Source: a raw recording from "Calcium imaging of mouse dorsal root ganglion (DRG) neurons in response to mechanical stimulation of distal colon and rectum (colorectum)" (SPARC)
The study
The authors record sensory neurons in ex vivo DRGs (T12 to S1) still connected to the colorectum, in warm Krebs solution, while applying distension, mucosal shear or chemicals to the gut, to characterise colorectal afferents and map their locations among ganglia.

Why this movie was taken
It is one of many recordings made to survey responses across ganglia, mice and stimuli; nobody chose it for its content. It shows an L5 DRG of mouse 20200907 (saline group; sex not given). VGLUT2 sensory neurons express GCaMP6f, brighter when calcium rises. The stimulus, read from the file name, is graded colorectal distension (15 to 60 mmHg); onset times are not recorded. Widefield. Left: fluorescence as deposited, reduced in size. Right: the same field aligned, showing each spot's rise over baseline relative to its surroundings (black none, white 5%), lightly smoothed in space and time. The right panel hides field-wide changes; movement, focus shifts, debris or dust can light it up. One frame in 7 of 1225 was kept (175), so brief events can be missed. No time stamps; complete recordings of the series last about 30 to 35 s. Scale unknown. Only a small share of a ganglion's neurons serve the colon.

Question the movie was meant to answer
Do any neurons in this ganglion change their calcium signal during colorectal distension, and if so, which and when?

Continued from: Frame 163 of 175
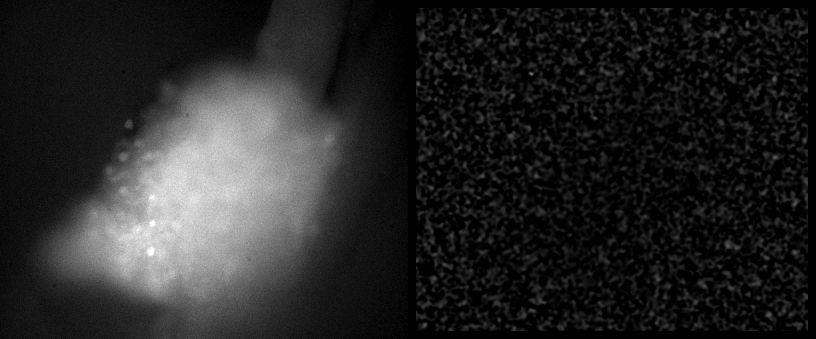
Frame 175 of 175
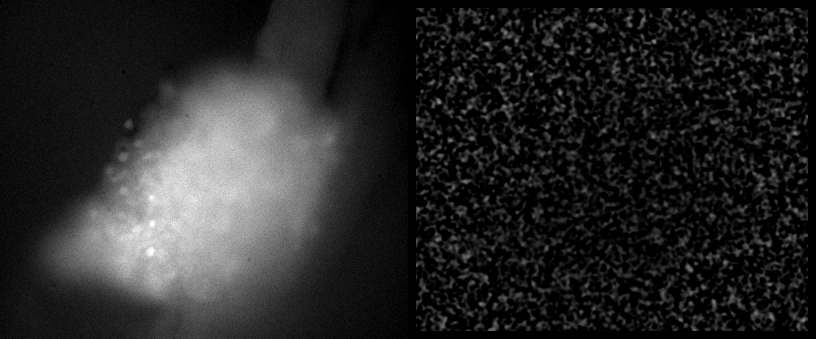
The ganglion's neurons end the recording at rest, with no soma showing a clear calcium rise over the last 2 s or so (assuming the usual length). The faint patch at the ganglion's edge fades within the next kept frames, so it was probably noise, and the candidate neuron near the tapered end shows at most a faint bump that does not stand clear of the grain. The bright somata keep their relative brightness. Near frame 167 the whole field, bath included, dims by a similar small amount, which is a change of light and not of calcium. In the very last frame the rise-over-baseline grain strengthens over tissue and empty bath alike, as at the start, which fits temporal smoothing running out of frames and not neurons firing together.

Over the whole recording, then, four displacements of the ganglion probably mark four pressure steps, and no neuron fired in step with them. One probable neuron near the tapered end brightened briefly and weakly, most clearly around frames 100 and 107, both with the gut apparently unloaded and as a step began, so it cannot be named as a stretch afferent. Few colonic stretch afferents probably lie among the resolved L5 somata, and deep or weakly firing ones could have been missed.

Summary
Stretch of the colorectum opens mechanically gated channels in afferent endings, and spikes travel toward the spinal cord. Where a spike invades the soma in the ganglion, voltage-gated channels admit calcium and GCaMP6f brightens, fading over a second or two.

In this L5 ganglion the resolved VGLUT2 neurons stayed almost entirely at rest (times assume a 30 to 35 s recording). A few somata near the tapered end were bright from first frame to last, so they showed a standing property and not a transient. The whole ganglion was displaced four times by about a tenth of a soma's width, at about frames 8 to 32, 41 to 65, 73 to 97 and 106 to 130 (4 to 5 s each). Recordings of this ganglion at other depths, and of the L1 ganglion of the same mouse, moved within about a frame of the same times. The displacements are therefore locked to the recording's schedule and probably mark the four pressure steps. One soma-sized spot near the tapered end brightened briefly at frames 99 to 101 and 106 to 108 (about 17 to 21 s). It did so more weakly and less certainly at 117 to 118, 130 to 132 and 136 to 138. Each rise faded within about a second. No soma showed a sustained rise.

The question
No neuron can be named as changing its calcium because of distension. One probable neuron near the tapered end changed its calcium weakly and repeatedly, with clear peaks at frames 100 and 107. The first came just after the third displacement ended, the second as the fourth began, and fainter ones came during the fourth and after it. This fits sparse ongoing firing better than pressure coding, though a weak response to the higher steps cannot be excluded. The displacements give probable step times, but no pressure was recorded. The recording argues against strong or prolonged firing in resolved somata, since brief soma-sized rises of about 3% should usually have been detected in the brighter tissue. It says little about deep cells: at another focal depth one soma in this ganglion pulsed repeatedly, and its site shows no clear signal here. Such scarcity is expected, as only 7 of 791 colorectal afferents lay in L5 in an earlier study, all high-threshold (PMC6513768). Spikes between kept frames, steady firing already in the baseline and field-wide changes could also escape notice.

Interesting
1. The ganglion moved with what is probably each pressure step. I am confident that the timing is shared between recordings, and fairly confident that the stimulus causes it, by a pull through the nerve or a movement of the bath. Simultaneous pressure recording, with and without the nerve held fixed, would decide. It also means that signals near these edges need a movement check.

2. One spot near the tapered end brightened repeatedly. I am fairly confident that it is one site and probably a neuron, because two clear rises matched in place and size and earlier jumps of the tissue lit nothing there. I have low confidence in any link to the gut. Unsmoothed traces from all 1225 frames, repeated distensions, unstimulated controls and retrograde tracing from the colon would test it.

3. A few somata near the tapered end stay much brighter than their neighbours. They may hold more GCaMP6f, have raised resting calcium or be damaged, or simply lie shallower. I am fairly confident of the steadiness (the two brightest are clipped in the fluorescence view), not the cause. Ratiometric calcium imaging, a viability dye and depth sectioning would separate these.

